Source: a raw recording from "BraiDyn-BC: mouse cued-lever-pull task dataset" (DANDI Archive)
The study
A shared collection pairing wide-field calcium imaging of mouse dorsal cortex with behavioural measurements over 15 sessions of learning to pull a lever for water after a tone. The same mice were also imaged at rest and, under anaesthesia, during sensory stimulation.

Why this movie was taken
It is one of many routine recordings, not picked for its content: awake rest after training day 1, animal satiated, lever free, no tones or rewards. Head-fixed male VG1-GC#60 (VGluT1-Cre::Ai162, 109 days) expresses GCaMP6s in excitatory neurons, imaged through intact skull; signal is population activity, not single cells. Left panel: blue-excited fluorescence, fixed contrast. Right panel: blue dF/F minus violet dF/F (reduces blood-flow signals; some remain on vessels), relative to each pixel's 25th percentile in the clip, -2.7% (black) to +19.6% (white); brighter = more active. Olfactory bulbs top, visual cortex bottom, left hemisphere left; the picture may be rotated or mirrored. Excerpt of 59.4 s, 199 frames, about 0.3 s each (9 raw frames averaged, so faster changes are blurred). Motion-corrected by the authors; no bleaching correction by the record's preparers. No spatial scale. Sensors logged lever pulls at 16.3 and 46.7-47.3 s, no licks; load-sensor movement was highest in the 16-18 and 46-50 s bins.

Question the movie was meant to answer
How does activity across the dorsal cortex vary during awake rest, and does it relate to spontaneous movement?

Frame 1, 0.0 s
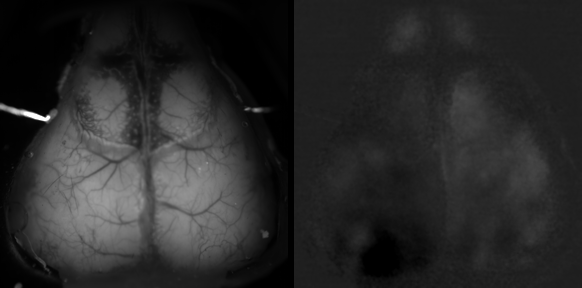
The dorsal cortex of an awake, head-fixed mouse is being viewed through the intact skull, with the olfactory bulbs in front, frontal motor areas behind them, somatosensory cortex at the sides and visual cortex at the back. Excitatory neurons carry GCaMP6s, which brightens when spiking lets calcium in, so each spot pools many cells and their processes, and the sensor's slow decay outlasts the spikes. Cortical areas are coupled through thalamic loops, long-range and callosal axons, and brainstem neuromodulators that track arousal; in other awake mice, spontaneous movements recruit much of this sheet. Here a sated mouse has no tones or rewards, so the question is how activity fluctuates on its own and whether it follows movement.

At this moment the cortex is fairly quiet, with most areas near their baseline, which is set low (each point's 25th percentile in the clip). Modest activity sits in both olfactory bulbs, perhaps linked to breathing or odour, and in frontal and lateral, probably motor and somatosensory, cortex of the right hemisphere, more than in the left. A patch of left posterior, probably visual, cortex lies at least 2.5% below baseline. Fluorescence before blood correction is as low there, so a local lull in firing is more likely than a correction error. No lever pull is logged here, so the asymmetry cannot be tied to one.

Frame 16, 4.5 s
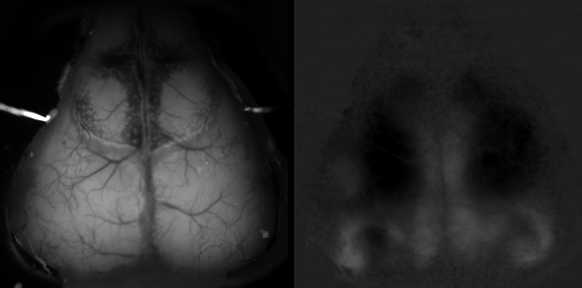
The cortex moves from a lopsided, scattered state to a mirror-symmetric one, with medial and posterior areas rising as the somatomotor areas fall silent. A small posterolateral patch in the right hemisphere flares at 0.6 s and fades, and both olfactory bulbs drop to baseline by 1.5 s. At 1.8 s matched posterolateral visual patches flash on both sides, about 3% above baseline, and are gone within 0.3 s, while two frontolateral strips light up with them, peak at 2.1 s and fade by 2.7 s. By 4.5 s, midline cortex, probably retrosplenial, and a rim around each presumed primary visual area are modestly active, while lateral frontal and somatosensory cortex sit below baseline on both sides.

Matched timing across hemispheres suggests callosal coupling or shared thalamic and neuromodulatory drive. Opposed retrosplenial and somatomotor activity is also described in other resting mice, and no lever pull is logged here.

The posterior lull proves not to be fixed to the left: it appears on both sides, deepens on the right at 3.0 s, then largely gives way to activity. Fluorescence before blood correction dips just as far, which favours shifting local firing over an artefact of static optics or blood flow.

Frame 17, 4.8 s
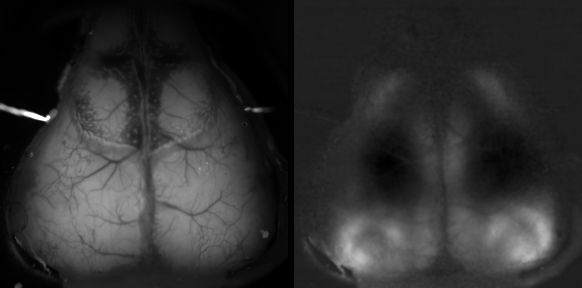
Visual cortex in both hemispheres switches on together, rising within one 0.3 s step from a faint rim to the strongest activity seen so far. The rim, probably higher visual areas around primary visual cortex, leads and stays brightest, while the centre, below its surroundings at 4.5 s, now fills in less strongly. Retrosplenial cortex rises modestly, and a matching strip of lateral frontal cortex, probably motor, lights up on each side. Somatosensory cortex between them remains below baseline, so this is a selective frontal-posterior pattern rather than a uniform arousal surge.

Such a quick, matched rise suits synchronized firing better than slower blood-flow change, and fluorescence before blood correction rises by as much. Shared drive from thalamus or neuromodulators, with callosal and frontal-visual connections, could coordinate it; an eye movement or visual input is also possible. No lever pull is logged, but smaller face or eye movements are not measured. The brain does not shift measurably in the image, so thin edges at the posterior margin are more likely scattered light than tissue motion.

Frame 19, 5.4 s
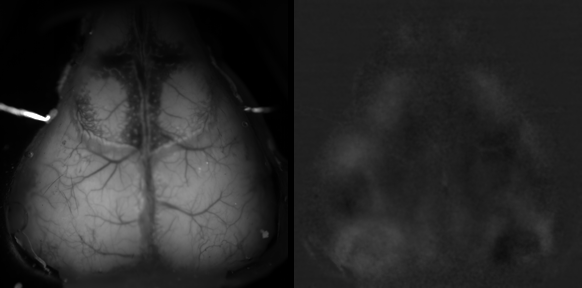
The visual burst proves brief. Within 0.3 s visual cortex loses most of its signal on both sides, the presumed primary area falling further below its surrounding rim, and by 5.4 s the hemispheres diverge: the left keeps a weak response while the right centre dips below baseline. Retrosplenial cortex subsides too, and somatosensory cortex recovers toward baseline, so the frontal-posterior opposition dissolves from both ends. The frontal strips outlast the visual peak but fade. The left one spreads posterolaterally at 5.1 s, leaving a modest patch in probably lateral somatosensory cortex that has no equally strong partner on the right.

Shared drive has probably lapsed, letting local or hemisphere-specific inputs dominate. GCaMP6s usually takes several hundred milliseconds or more to decay, so this fall is abrupt, yet fluorescence before blood correction drops just as steeply; a faulty correction therefore does not explain it. Ongoing firing probably sank below its earlier level as the burst ended. Some GCaMP6 mouse lines show brief, large epileptiform flashes, but these are typically absent from visual cortex (PMC5604087). No lever pull is logged.

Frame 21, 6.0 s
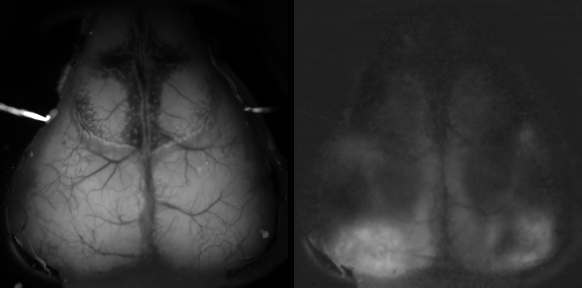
Visual cortex fires up again, about 1.2 s after its first peak, but this time the left hemisphere leads. Left visual cortex brightens by 5.7 s and strengthens through 6.0 s, including its centre. On the right, the rim reactivates first around a still-suppressed centre, which has only partly recovered by 6.0 s. Retrosplenial cortex follows a similar order, rising on the left and then along both sides of the midline, as expected from its strong connections with visual areas.

The lateral frontal strips fade while medial frontal cortex rises weakly, so the earlier frontal-visual pairing is not obligatory. The left lateral somatosensory patch dims, and a smaller spot, possibly its counterpart, appears on the right.

Recurrence suggests waxing and waning thalamocortical or arousal-related drive, with unequal local excitability. This two-step build fits GCaMP6s accumulation, and nearly all of it is present before blood correction, so faint vessel outlines mark only a small blood contribution. No lever pull is logged.

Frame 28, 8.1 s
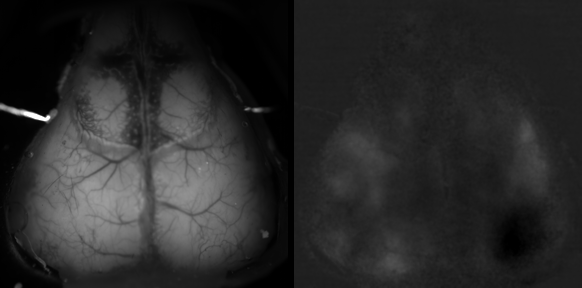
Visual cortex sustains its second burst for over a second, then shuts down as lateral somatosensory cortex takes over. The left side is strongest around 6.3-6.6 s and stays active through 7.2 s, while the right centre fills in more weakly. The right side fails first, by 7.5 s; the left drops in two abrupt steps, at 7.5 and 8.1 s, to a small posteromedial remnant. Retrosplenial cortex fades before left visual cortex does, so their coupling is loose.

Lateral somatosensory cortex, possibly whisker or face regions, rises on the right from 7.5 s and on both sides by 8.1 s. The posterior-somatomotor opposition thus reverses, perhaps through shifting thalamic drive or unmeasured whisking; no lever pull is logged.

The left side's stepwise fall, like the first burst's, is steeper than GCaMP6s decay alone would predict, which suggests that firing stops suddenly and ongoing activity falls with it. The right visual centre ends deeply below baseline, probably a synchronized lull in firing. Delayed blood inflow could mimic this, but it should darken the violet reference as well, and the reference does not dip there.

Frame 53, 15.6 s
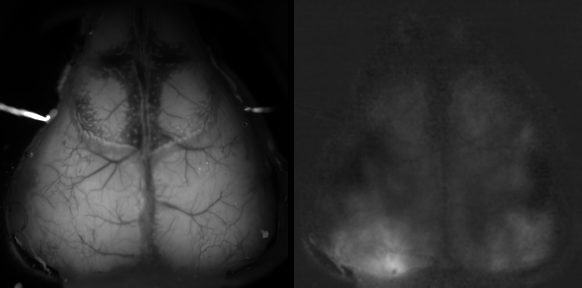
Visual cortex goes through a full cycle of burst, deep suppression and recovery. Both sides peak together at 9.0 s, including the right region that was suppressed at 8.1 s, so that lull was readily reversible. By 9.6-9.9 s both have collapsed; the right dips first, and after a partial return a broad right patch and a narrower left one lie far below baseline at 11.7-12.0 s. Recovery runs from the right rim inward, with its centre last, while lateral frontal cortex rises briefly on both sides at 13.2-13.5 s. A left posteromedial visual focus then leads from 14.1 s, peaks at 15.0 s at about 15%, and is already fading at 15.6 s.

Synchronized firing followed by a network down-state could explain the cycle. The left now dips too, 2-3 s after a burst, as delayed blood inflow might, but fluorescence before correction falls as far or further than the corrected signal and the violet reference changes little, so lost firing is more likely.

The olfactory bulbs stay active through the collapse, so the loss is not cortex-wide. By 15.6 s medial frontal cortex is modestly active on both sides, with lateral somatosensory cortex slightly suppressed. This precedes the pull logged at 16.3 s, but similar visual bursts occurred without pulls, so a preparatory role is only a guess.

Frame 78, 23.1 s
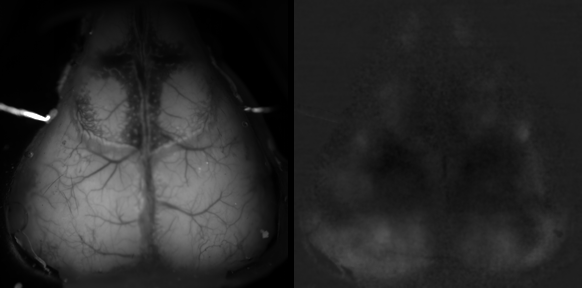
The movement episode recruits a pattern not seen earlier: from 16.5 s, in the first frame after the logged pull and within the 16-18 s movement peak, two matched patches light up behind the frontal areas, probably limb and trunk somatosensory cortex with adjoining motor cortex. They reach about 6% at 16.8 s, the right slightly stronger, and the olfactory bulbs brighten with them, peaking at 17.1 s; the left visual focus has collapsed just before. Activity on both sides suggests whole-body adjustment rather than one paw alone, combining motor signals with sensory feedback; their order is unresolved here. The patches weaken by 18.0 s and are gone by 19.2 s, in line with movement ending and GCaMP6s decaying.

Visual cortex splits at 18.6 s, the left centre falling far below baseline while the right stays active and the bulbs undershoot. It then resumes its bursts on both sides at 19.2 s, patchier on the left, broadens at 20.7-21.0 s and is fading by 21.9 s. Medial frontal cortex joins around 21 s without a logged pull, further weakening a preparatory role at 15.6 s.

By 23.1 s, the limb-trunk areas sit below baseline while visual cortex stays weakly active. Reduced firing during stillness is plausible.

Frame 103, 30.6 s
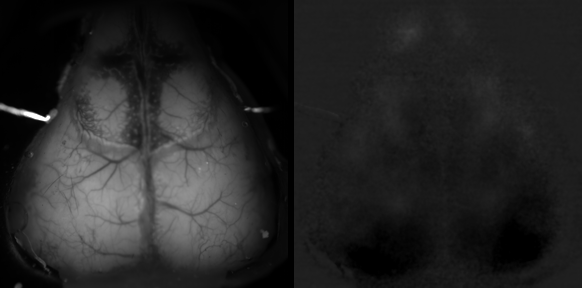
Frontal and visual cortex swing into opposition, without a logged pull. By 24.3 s both presumed primary visual areas have fallen far below baseline, while matched frontal areas, probably secondary and adjoining primary motor cortex, light up with retrosplenial cortex and left lateral somatosensory cortex. The frontal-retrosplenial pattern persists at 25.5 s as visual cortex partly recovers and a right lateral somatosensory strip peaks. By 27.0 s activity has retreated to the lateral margins. Retrosplenial cortex can therefore oppose visual cortex, not just follow it loosely; an internally generated state or unmeasured face movement might drive this.

Visual cortex then dips on the left alone at 28.2 s, recovers to leave a right focus at 29.4 s, and falls on both sides at 30.6 s, losing about 3% within a single 0.3 s step. That drop follows no strong burst, is as steep before blood correction, and leaves the violet reference flat, so it is neither delayed blood inflow nor the tail of a calcium transient. Ongoing firing probably stops in both visual areas together.

Both olfactory bulbs strengthen at 28.2-29.4 s while most cortex is quiet, perhaps through sniffing, then fade, the left less completely.

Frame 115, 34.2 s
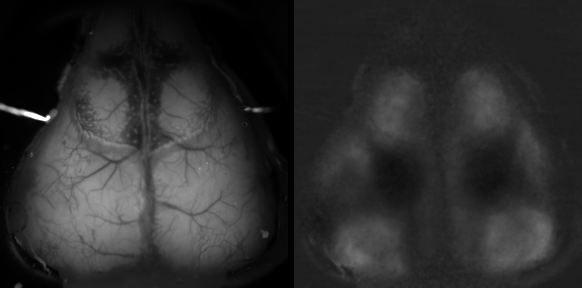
Frontal and visual cortex, opposed at 24.3 s, now fire together, so their relationship switches between network states. First, visual cortex escapes suppression locally: by 31.2 s matched posterolateral foci light up beside still-depressed medial parts, perhaps corresponding points of the two visual maps. The right focus weakens first while medial cortex rises faintly along the midline, and most cortex is quiet by 32.4 s.

Matched frontal strips stir at 33.6 s, when the right visual centre is still below baseline. By 34.2 s frontal areas, both visual regions and lateral somatosensory margins are active, while the presumed limb-trunk areas fall below baseline. This revives the 4.8 s motif, now with the lateral margins added, suggesting a recurring network state set by shared thalamic or neuromodulatory drive.

The limb-trunk areas, active around the 16.3 s pull, are now suppressed with no pull logged, which fits reduced limb drive or feedback, though blood signal could deepen the dip. The bulbs fade too, so this is not uniform arousal.

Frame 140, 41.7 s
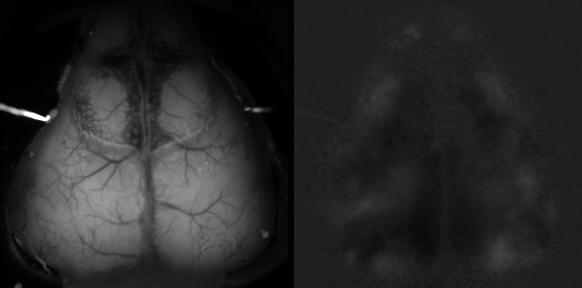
The cortex passes through three states in about five seconds, without a logged pull and with the load sensor flat. The shared frontal-visual activity is gone by 35.4 s. At 36.6 s the visual rims return around weaker centres, and the limb-trunk areas, suppressed at 34.2 s, rise modestly, more on the right. By 37.8 s matched frontal areas and lateral somatosensory strips, probably face and mouth regions, dominate over a low medial posterior cortex; unmeasured whisking or jaw movement could drive this.

By 39.3 s activity has shifted to both olfactory bulbs, medial frontal cortex and nearly the whole posterior sheet, including limb-trunk and posterior somatosensory cortex, with matched posterolateral visual foci, strongest on the right, resembling those at 31.2 s. The bulbs peak at 39.6-39.9 s, higher than at any earlier time, so sniffing with a rise in arousal is plausible. About four fifths of the sheet is active, as at 17.1 s after the first pull, so activation this broad requires neither a pull nor movement that the load sensor detects. Most of it is present before blood correction. It fades through 40.5 s as the foci become patchy, and by 41.7 s posterior midline cortex is below baseline.

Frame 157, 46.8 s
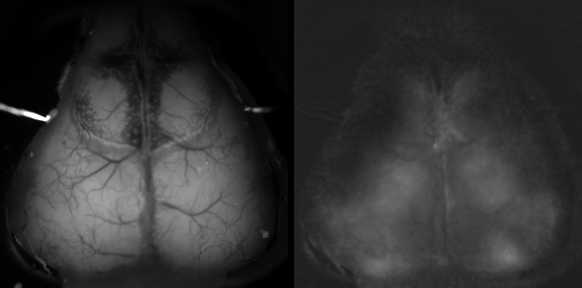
A second movement episode recruits medial and posterior cortex. At 46.8 s, just after the logged pull begins, paired patches in probably limb-trunk somatosensory and adjoining parietal cortex rise with medial frontal and visual cortex. They were weak or absent at 45.9 s and begin to climb at 46.5 s, a frame that overlaps the pull onset, so they could carry motor commands, sensory feedback or arousal. Their resemblance to the patches at 16.8 s strengthens the movement link, although the bulbs now stay near baseline and lateral frontal and somatosensory areas remain low, especially on the left. The brain image does not shift measurably, and the patches are as strong before blood correction, so neither tissue motion nor correction explains them; the bright midline vessel may still reflect blood.

Beforehand, the hemispheres uncouple: at 42.6 s a right visual focus flares while left visual cortex falls far below baseline, so shared drive does not always bind these foci. The left recovers a matching focus by 44.4 s, and both persist into the pull. Lateral frontal strips peak around 43.5 s and disappear by 45.9 s; with no pull logged then, they could reflect facial movement or internal drive, and a preparatory role remains unproven.

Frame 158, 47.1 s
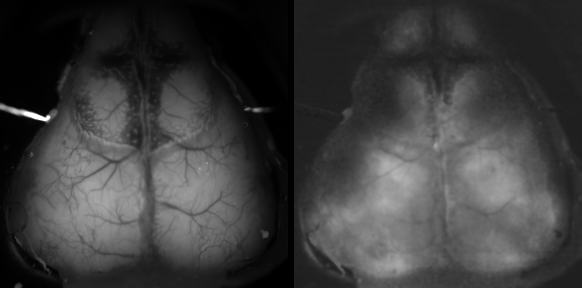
The second movement episode now becomes a broad cortical activation while the logged pull is still under way. The paired limb-trunk and parietal patches strengthen sharply within 0.3 s and become the dominant sites on both sides. Medial frontal and visual cortex rise more moderately, and the right visual focus loses its prominence as the cortex around it catches up. Both olfactory bulbs switch on too, so the mismatch with 16.8 s that I noted in the previous frame was only a brief lag.

Limb feedback and motor-related signals probably drive the patches, while arousal or sniffing could add the wider rise. Left lateral frontal and anterior somatosensory cortex stay low, so recruitment remains selective. The speed fits GCaMP6s accumulating during sustained firing better than slow blood inflow. About nine tenths of the patch signal is already there before blood correction and the tissue does not shift, so the rise comes mainly from neurons.

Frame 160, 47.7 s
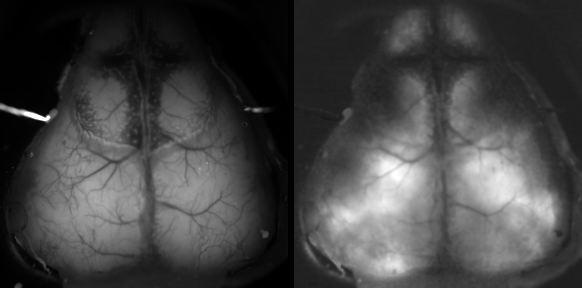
The limb-trunk and parietal areas keep climbing after the logged pull ends at 47.3 s, reaching the strongest activity so far, 16-18%, by 47.7 s. Load-sensor movement is high throughout the 46-50 s bins, so continued limb or postural adjustment could sustain the firing, and GCaMP6s also reports spikes with a delay. On each side, activity extends posterolaterally from these patches in a nearly continuous band to the lateral foci, probably lateral visual cortex. The left posterior visual margin, medial frontal cortex and both bulbs strengthen as well.

Retrosplenial cortex and the presumed primary visual centres rise less. Lateral frontal cortex gains only about 1%, and anterior somatosensory cortex under a third of the limb-trunk rise. This suggests movement-linked drive plus arousal, perhaps with sniffing, rather than uniform excitation. The midline vessel flips from bright to dark by 47.4 s while cortex keeps brightening, so blood signal probably caused the earlier midline glow but cannot readily explain the broad cortical rise. Blood inflow is nevertheless beginning: by 47.7 s the correction supplies over a quarter of the displayed limb-trunk signal.

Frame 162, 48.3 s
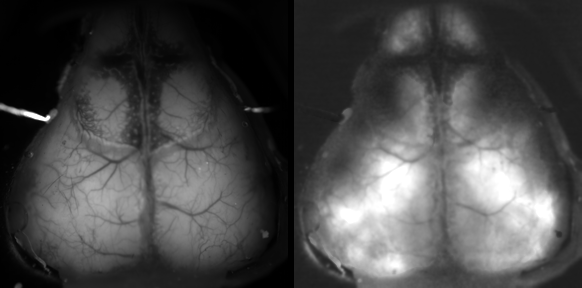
The movement-linked activation reaches a plateau in the limb-trunk and parietal areas and spreads backward into visual cortex. The paired patches make their main gain by 48.0 s, about 0.7 s after the logged pull ended, then level off; the display saturates over the brightest cortex, but fluorescence before blood correction shows both sides easing by 48.3 s. From 48.0 to 48.3 s the larger gains are posterior: the lateral visual foci intensify on both sides by similar amounts, and the areas medial to them, including the weaker presumed primary visual centres, fill in by 2-3%, retrosplenial cortex by less than 1%.

This order fits limb drive or feedback reaching a steady level while a slower arousal-related input builds in visual cortex; in other awake mice, running and pupil dilation first depolarize primary visual cortex (PMC5883328). GCaMP6s integration could also stretch the apparent sequence. The bulbs stay active. Lateral frontal cortex stays near baseline and anterior somatosensory cortex rises only to about 5%, so recruitment is still selective. Blood inflow is now under way, and correcting for it adds about a fifth of the displayed limb-trunk signal.

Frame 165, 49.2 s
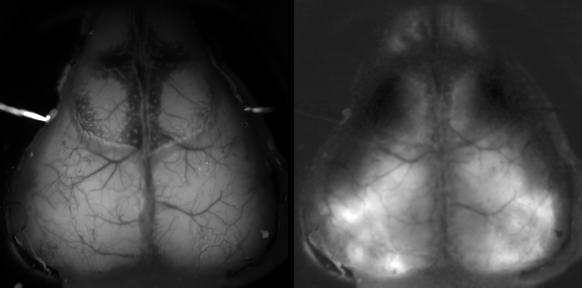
The movement-linked activation now winds down from the front, leaving visual cortex as the most active region. The limb-trunk and parietal patches lose signal step by step from 48.6 s, while medial frontal cortex, retrosplenial cortex and both bulbs fade alongside them. The lateral visual foci and left posterior visual margin hold up best, around a weaker left centre. Before blood correction the contrast is sharper: limb-trunk fluorescence has halved by 49.2 s, whereas visual cortex keeps most of its signal. This supports limb drive or feedback ending before an arousal-related or visual input, although visual cortex also peaked later, so GCaMP6s decay alone could stretch the difference. Blood inflow makes the displayed decline depend increasingly on the correction; the load-sensor bin is too coarse to show whether movement has stopped.

Lateral frontal cortex sinks from slightly above baseline to more than 1% below it on both sides by 49.2 s. Reduced firing in probably orofacial motor areas, through withdrawn thalamic drive or local inhibition, is plausible. The fall of 2-3% also occurs before correction, although the correction deepens the low, mainly on the right.

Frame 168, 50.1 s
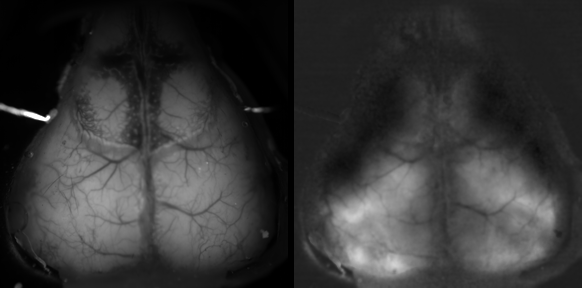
The movement-linked state keeps relaxing: both limb-trunk and parietal patches, the lateral visual foci and retrosplenial cortex dim smoothly together, while the bulbs have already fallen fastest, nearly to baseline by 49.5-50.1 s. Right visual cortex begins to break from this shared decay at 50.1 s, its centre losing about a third of its signal in one 0.3 s step while the left posterior visual margin holds. Visual and limb-trunk cortex are still displayed as active almost 3 s after the pull ended. For limb-trunk cortex, however, about two thirds of the remaining signal comes from the blood correction, so its firing may have nearly returned to rest, whereas lateral visual cortex remains clearly active without correction. Limb drive ending before a visual or arousal input therefore stays plausible. The bulbs' quicker loss may mean sniffing has ended, but breathing is not measured.

The low meanwhile moves backward along the lateral margins. The lateral frontal low softens slightly, whereas lateral somatosensory cortex, probably whisker or face regions, sinks on both sides, deepest on the left just in front of the still-active visual focus. Withdrawn thalamic drive or local inhibition could silence these areas in turn, although a delayed blood-flow change spreading after movement could contribute.

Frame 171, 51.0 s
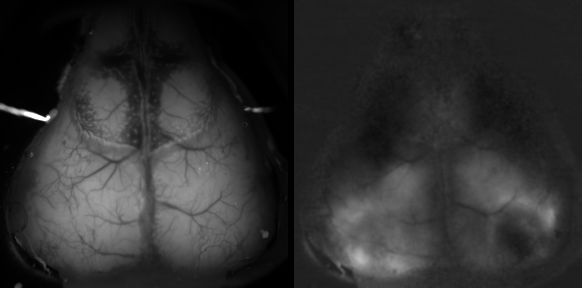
The shared relaxation after movement breaks up as the right presumed primary visual area shuts down on its own. Its centre, falling faster than its surroundings since 50.1 s, reaches baseline or slightly below by 51.0 s, while the lateral visual focus right beside it stays active. Left visual cortex holds almost level until 50.7 s, then starts a steep fall of its own by 51.0 s, though its posterior focus stays strong. Limb-trunk and parietal cortex continues its smooth displayed decline.

The right centre has dropped out after earlier bursts too (8.1 and 12.0 s), so it probably enters a local down-state readily, through inhibition or lost thalamic input. In other awake mice, arousal depolarizes primary visual cortex and then hyperpolarizes it (PMC5883328), which could add to the drop after this movement. The fall is as steep before blood correction, where the centre ends 2-3% below baseline, so correction error does not create it.

The left lateral somatosensory low recovers toward baseline instead of advancing into visual cortex, which weakens my idea of suppression travelling steadily backward. Lateral frontal cortex stays low.

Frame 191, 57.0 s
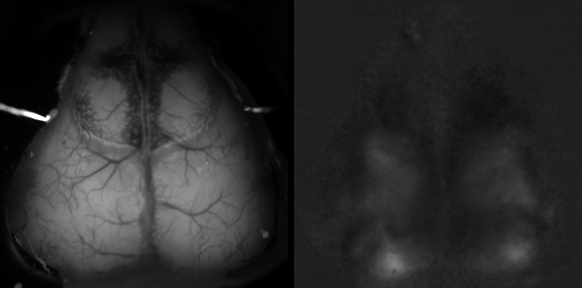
After the main movement peak, visual cortex fires one more broad burst, then activity contracts into small paired foci. The left visual centre first collapses to near baseline by 51.6 s, about a second after the right. At 51.9 s both visual regions strengthen and the right centre starts recovering inside an active rim, while lateral frontal and somatosensory cortex form a band 1-1.5% below baseline on each side. The left somatosensory recovery I noted at 51.0 s was therefore only brief. By 52.5 s the burst has collapsed, leaving both visual centres dark inside their rims, and by 53.1 s most of the band has lifted, except on the left. That reciprocity suggests competing thalamocortical states, and the quick reversal argues against a slow blood-flow response alone.

A left posteromedial visual focus emerges at 54.0 s, and a matching right one is clear by 55.8 s. Both persist at 57.0 s, perhaps at corresponding points of the visual maps. The bulbs swing from below baseline at 51.9 s to active at 53.7-54.0 s and below again by 54.6 s, possibly a sniff.

Limb-trunk cortex keeps weak paired activity at 57.0 s, with a fresh anterior spot on the left. No pull is logged, so small unlogged movements or internal drive could sustain it, and residual blood correction may inflate it.

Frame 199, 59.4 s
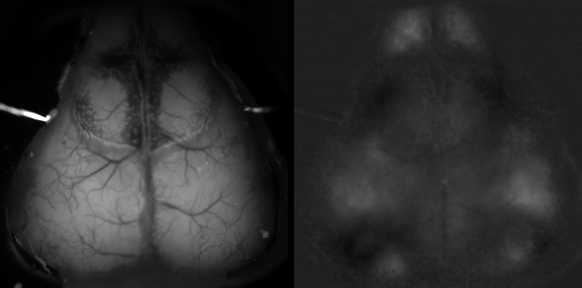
Whisker-related cortex and the olfactory bulbs now switch on together, ending a brief lull. Until 58.5 s the bulbs stay near baseline, while limb-trunk activity and the paired visual foci generally fade. By 59.1 s matched patches rise in posterolateral somatosensory cortex, probably the barrel fields, along with both bulbs; all strengthen by 59.4 s, the right patch most. Rodents couple exploratory whisking with sniffing through medullary circuits (PMC4887653), so exploratory sniffing could drive this pattern, although neither was measured. The same region rose with the bulbs at 17.1 and 39.3 s, but as part of much wider activation. Medial frontal and retrosplenial cortex rise weakly, perhaps with arousal, while lateral frontal cortex sinks again.

Visual cortex splits instead: small medial foci persist as the areas lateral to them fall below baseline, deepest on the left. Lost thalamic drive or local inhibition is plausible, though blood signal could deepen the dip.

No pull is logged. Across the clip, the logged pulls accompany paired limb-trunk activation. The first pull's is modest, and visual bursts of up to 15% occur without one; only the second episode exceeds them. Lever movement therefore explains only part of the variation.

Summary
The dorsal cortex of this resting mouse keeps switching among coordinated network states. GCaMP6s in excitatory neurons reports pooled firing, smoothed by slow calcium clearance; callosal axons, thalamic loops and neuromodulators probably pair the hemispheres. Early on, activity is modest and lopsided (0.0 s). Visual cortex then bursts with lateral frontal cortex (4.8 s), recovers for a longer burst, and gives way to lateral somatosensory cortex as the right visual area falls silent (8.1 s). Paired limb-trunk areas activate around the first movement (16.5-17.1 s). Frontal and visual cortex later oppose each other (24.3 s), fire together (34.2 s), and are followed by a broad activation led by the olfactory bulbs and posterior cortex, without a logged pull (39.3 s). The second movement brings the strongest response: limb-trunk and parietal cortex lead, visual cortex fills in (46.8-48.3 s), and both relax over seconds. Another visual burst (51.9 s) precedes a lull, then probable barrel cortex and the olfactory bulbs activate together (59.4 s).

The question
The movie answers this partly. Activity clearly varies during rest, through mostly bilateral patterns that recur and sometimes split between hemispheres (4.8, 8.1, 18.6, 24.3, 34.2 and 42.6 s). A relation to movement is supported by place more than by size: both logged pull episodes, also the periods of highest load-sensor movement, accompany paired limb-trunk activation (about 6% at 16.8 s; at least 19% at 48.0 s), and limb-trunk cortex follows the load sensor closely in three other recordings of this dataset, two from other resting mice. The relation is incomplete: averaged over the cortex, the first movement is no stronger than the visual burst at 6.3 s or the broad activation at 39.3 s, both with the load sensor flat. Two episodes in one mouse cannot establish a reliable association, and 0.3 s averaging with slow GCaMP6s cannot separate command from feedback. Whisking, sniffing, eye movements and arousal were not measured. Blood signal is small at rest, but after 48 s the correction supplies a growing share, up to about two thirds of the limb-trunk signal by 50 s.

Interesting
1. Visual cortex repeatedly enters deep local lulls, on one side (left at 0.0 s, right at 8.1 s) or both (24.3 and 30.6 s), sometimes within 0.3 s. Fluorescence before correction dips as far while the violet reference stays nearly flat, so blood flow is an unlikely cause. These could be local down-states in an awake brain. Confidence is good that firing falls, low about mechanism. Electrodes in both visual areas, with pupil video, would test this.

2. Lateral frontal cortex stays near baseline as limb-trunk cortex peaks (about 1% at 48.3 s) and sinks below it at 49.5 s, yet reaches 3-4% at 34.2 and 43.5 s without a pull. In the three other recordings it also fails to follow the load sensor, and in one mouse it runs opposite. Limb movement may suppress orofacial motor areas. The contrast is clear, the interpretation tentative. Face and paw video plus inhibitory-neuron imaging across many movements would test it.

3. The olfactory bulbs and probable barrel cortex rise together at 59.4 s, and within wider activation at 17.1, 39.3 and 48.3 s, but the bulbs are active with quiet barrel cortex at 28.8 s and lateral somatosensory cortex is active with quiet bulbs at 8.1 s. Sniffing may couple to whisking only in some states. Confidence is low, from one focal joint event. Simultaneous breathing and whisker recording, then blocking nasal airflow, would test this.

